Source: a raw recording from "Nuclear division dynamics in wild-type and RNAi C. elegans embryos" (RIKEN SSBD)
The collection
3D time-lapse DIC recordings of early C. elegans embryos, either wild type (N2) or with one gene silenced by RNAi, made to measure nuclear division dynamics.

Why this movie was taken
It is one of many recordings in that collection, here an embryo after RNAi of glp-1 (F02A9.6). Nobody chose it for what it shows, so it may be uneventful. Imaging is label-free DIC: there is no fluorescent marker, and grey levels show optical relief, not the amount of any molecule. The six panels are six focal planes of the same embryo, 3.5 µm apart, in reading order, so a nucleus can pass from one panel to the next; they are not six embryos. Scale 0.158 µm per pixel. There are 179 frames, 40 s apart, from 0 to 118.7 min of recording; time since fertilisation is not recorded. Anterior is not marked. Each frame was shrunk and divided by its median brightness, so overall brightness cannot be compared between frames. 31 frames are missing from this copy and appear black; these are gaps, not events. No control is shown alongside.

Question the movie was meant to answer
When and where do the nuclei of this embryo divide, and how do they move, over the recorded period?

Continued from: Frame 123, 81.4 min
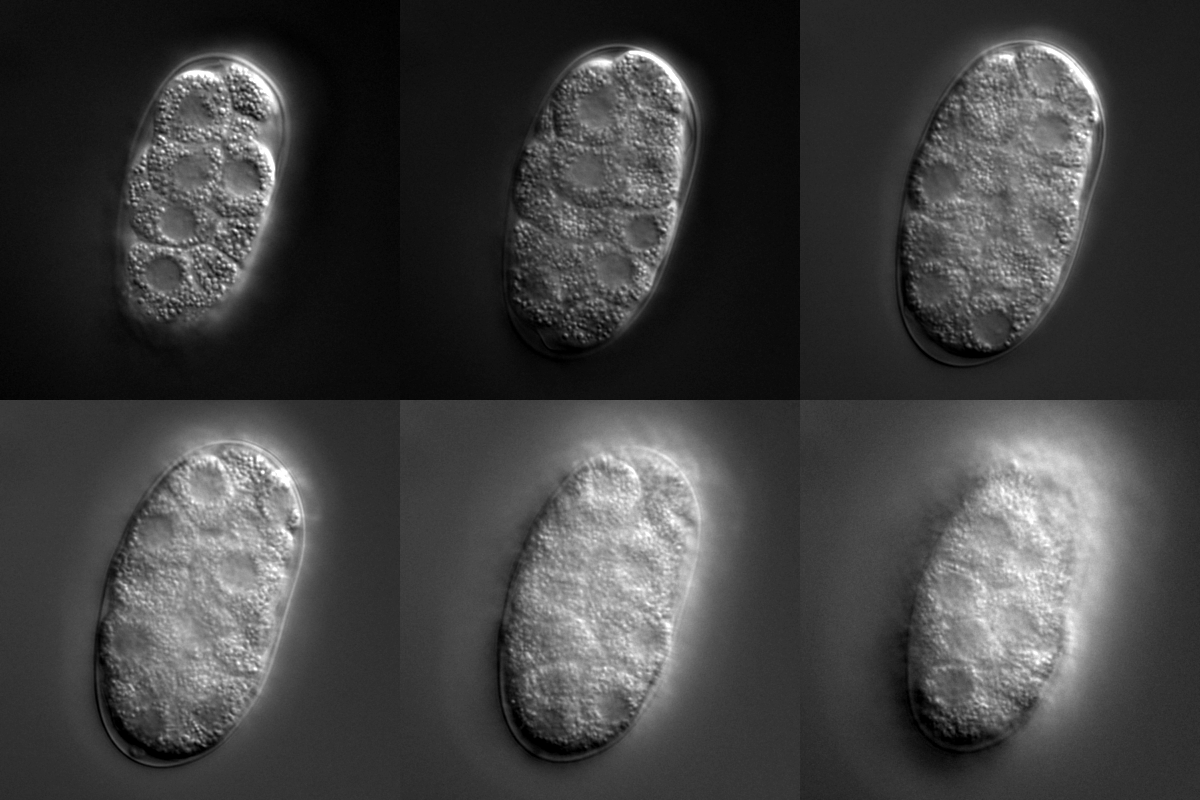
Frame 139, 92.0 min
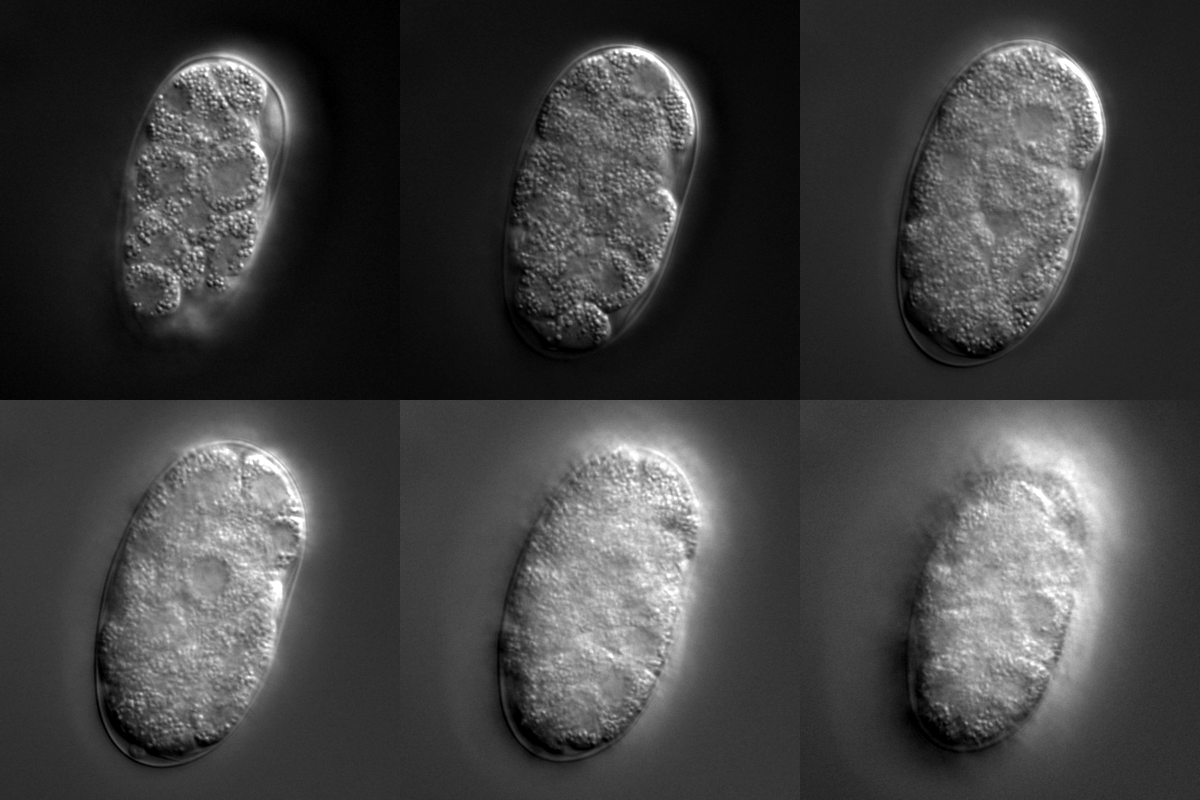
The embryo is gastrulating while C's daughters divide and another AB wave begins. Both C daughters, large posterior nuclei on the left, lose their outlines between 82.7 and 84.0 min, and small nuclei appear in their place by 84.7–86.0. This is about 23 minutes after C divided.

The anterior E daughter's nucleus, followed continuously in the fourth plane since the previous AB interphase, moves from near the ventral surface toward the embryo's centre. By 92.0 min it has travelled nearly 8 µm inward, mostly between 78 and 90 min; its posterior sister follows by about 4 µm. A ventral notch marks where they left, and neighbours lie on either side. Apical actomyosin constriction is the known driver of this ingression in wild type (PMC10081768), but DIC does not show myosin. E fate, which depends on P2's Wnt-type signal, therefore looks intact.

Most AB nuclei stay crisp until 88.7 min, blur from 90.0, and by 92.0 many anterior ones have gone. A broad left anterior cell becomes small rounded ones, one at the anterior tip a plane deeper, consistent with cytokinesis. About 24 minutes separate the waves, fitting normal lengthening. Both E nuclei stay sharp throughout. GLP-1-dependent fates remain untested.

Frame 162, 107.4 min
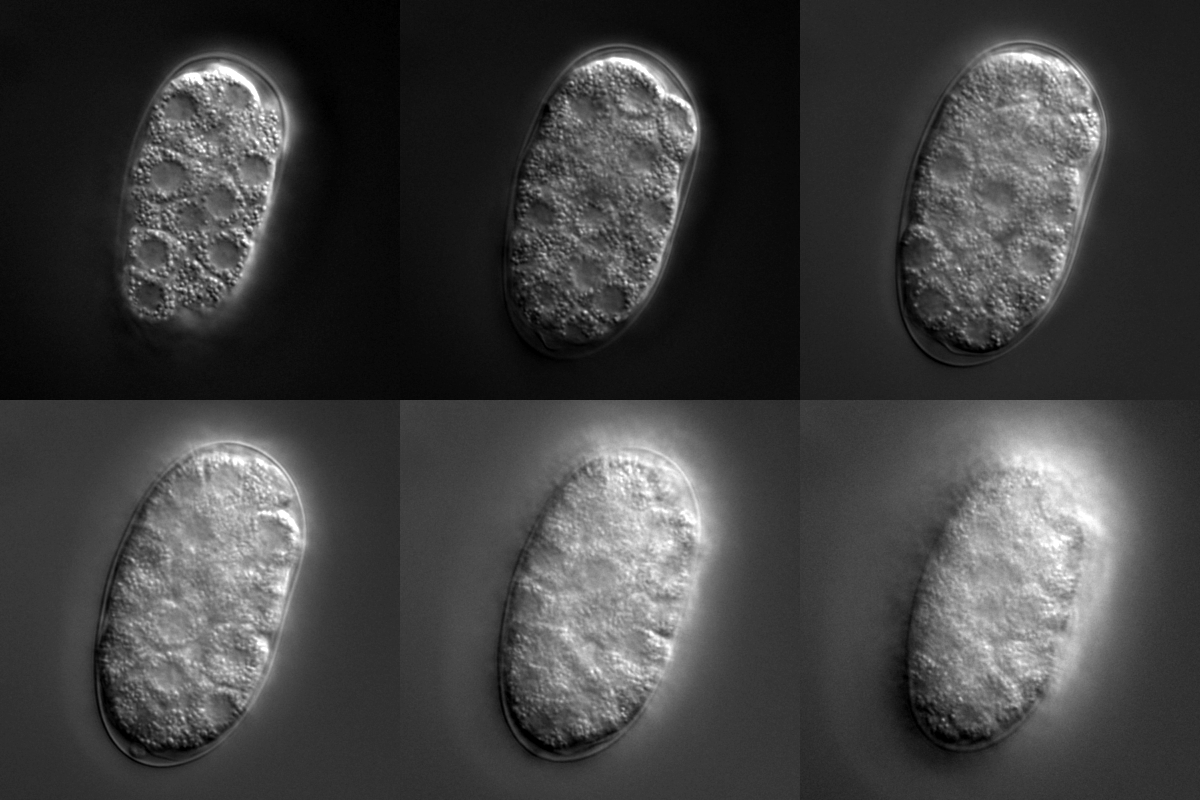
The AB wave has finished, and the ingressed E daughters have now divided inside the embryo. By 94.7 min the small rounded cells at the anterior tip had flattened and AB nuclei were returning; many left-side cells hold compact nuclei by 100.0 that stay crisp at 107.4, so no new AB mitosis is visible.

The anterior E daughter's nucleus stayed sharp in the fourth plane until 96.0 min and had gone by 98.0. Two nuclei then sit at nearly the same place in the third and fifth planes, which supports a left–right division rather than movement through depth. Its posterior sister's nucleus softens from 98.0 min and is lost from its plane by about 100. Both divided after moving inward and roughly 40 minutes after E itself did, close to the wild-type 40–42 minutes set by high WEE-1.1 (PMC4152275). The ventral cleft is shallower by 107.4 min, probably as neighbours close over the site.

A large posterior-ventral nucleus in the third plane, in D or P4, disappears between 102.7 and 105.4 min; bulging cells replace it, with nuclei in the planes on either side. Normal E timing argues against a general cell-cycle defect but does not test GLP-1-dependent fates.

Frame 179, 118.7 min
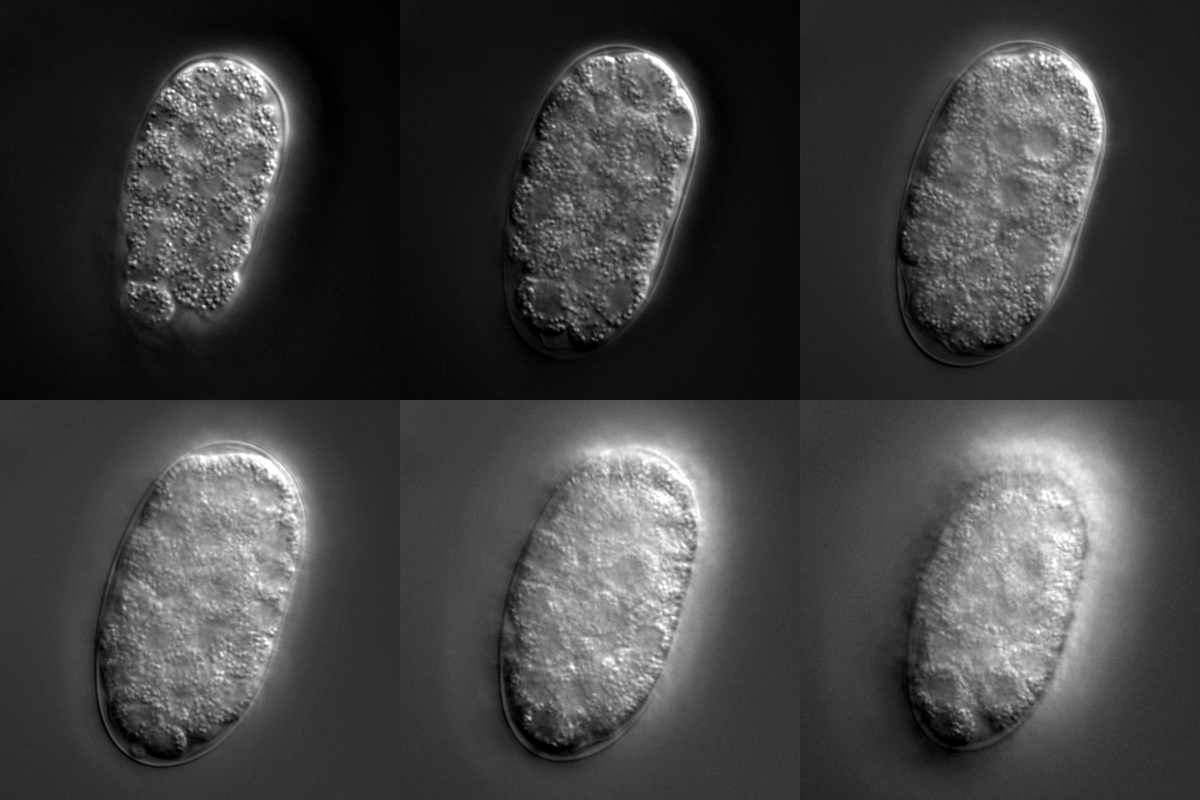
The embryo ends the recording as C granddaughters divide and the next AB wave is only starting. The first cells to change on the presumed left surface are posterior and dorsal. One loses its nucleus between 111.4 and 112.7 min, another at 113.4–114.0, and a cell bulges at the posterior-dorsal edge at 114.0–114.7; small nuclei return by 116.0. Their positions trace back to the nuclei that appeared when C's daughters divided, though these were faint during the 90-minute wave, so they are probably C-derived, with a cycle near 29 minutes.

Anterior nuclei, which are AB-derived, stay sharp until 114.0–116.0 min. They then blur, and by 118.7 an anterior cell has rounded and parted from its neighbour, consistent with mitosis. That is roughly 26 minutes after the last AB wave, a further normal lengthening, and most of this wave falls after the recording.

Inside, at least three large E-derived nuclei stay sharp. The ventral notches and posterior-ventral gap have smoothed out, leaving cells close against the eggshell, as expected when neighbours cover the ingressed cells.

Proliferation, packing and gastrulation look broadly normal. This neither confirms knockdown nor tests the fates that GLP-1 specifies.

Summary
In the early embryo, asymmetrically inherited fate and cell-cycle regulators give each lineage its own division clock, while spindles, contractile rings and adhesion position the daughters. Here the zygote relaxed its pseudocleavage furrow as its pronuclei met (0–1.3 min), then divided unequally by 11.3 min. AB divided about two minutes before P1 (20–22.7 min), giving a normal-looking four-cell layout. The AB daughters split left–right with a skew (33–35 min), then EMS (about 38) and P2 (about 41) divided. MS (53–57), E (56–59), C (59–61) and P3 (about 67) followed in the normal order. AB waves came near 47–50, 65–67 and 90–92 min, and another began at about 116–118, so AB cycles lengthened from roughly 13 to 26 minutes. From about 78 min the E daughters moved inward, beginning gastrulation, and divided inside at about 97–100. No early defect was evident, but knockdown and GLP-1-dependent fates were not tested.

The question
The movie answers this well to about 12 cells and partly afterwards. Pronuclei meet and centre (0–4.7 min), AB precedes P1 (18.7–22.7), the AB pair divides through depth (32–37.3), EMS divides along the body axis (36–38.7), and P2 divides at the posterior end (40.7–41.3). Nuclei also move: ABpl's shifts within its cell between 37.3 and 40.7 min, and the anterior E daughter's travels about 8 µm from the ventral side inward between 77 and 95 min. Later divisions can be followed for MS, E, C and P3 and their daughters, but most individual AB divisions only as waves. Missing frames, coarse depth sampling and overlapping cells prevent complete tracking, and single recordings cannot attribute small timing differences to glp-1.

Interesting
1. AB's furrow closed unevenly, finishing in the first planes while cytoplasm still joined the daughters deeper down (21.3 min). Contractility or ring anchorage may differ around the cell. Confidence is moderate; myosin and membrane markers in an end-on view would test it.

2. The AB daughters skewed as they divided (34.7 min), and the skew persisted at 37.3. In other work, chiral counter-rotating cortical flows drive this skew in AB cells but not in P/EMS cells (PMC7394549). The skew is fairly certain, the mechanism inferred; cortical-flow imaging with RhoA or formin perturbation, and confirmed focal order, would test it.

3. The E daughters stayed in interphase through the AB wave at 90–92 min, ingressed, and divided about 40 minutes after E, the anterior one left–right. This matches the wild-type 40–42 minutes (PMC4152275), so the P2–EMS signal that delays them seems to work when glp-1 is targeted, as expected of a separate pathway. Confidence is fairly high for the movement and timing, lower for knockdown; histone-marked lineaging with a GLP-1 fate reporter would show whether E timing stays normal while ABp-derived fates change.

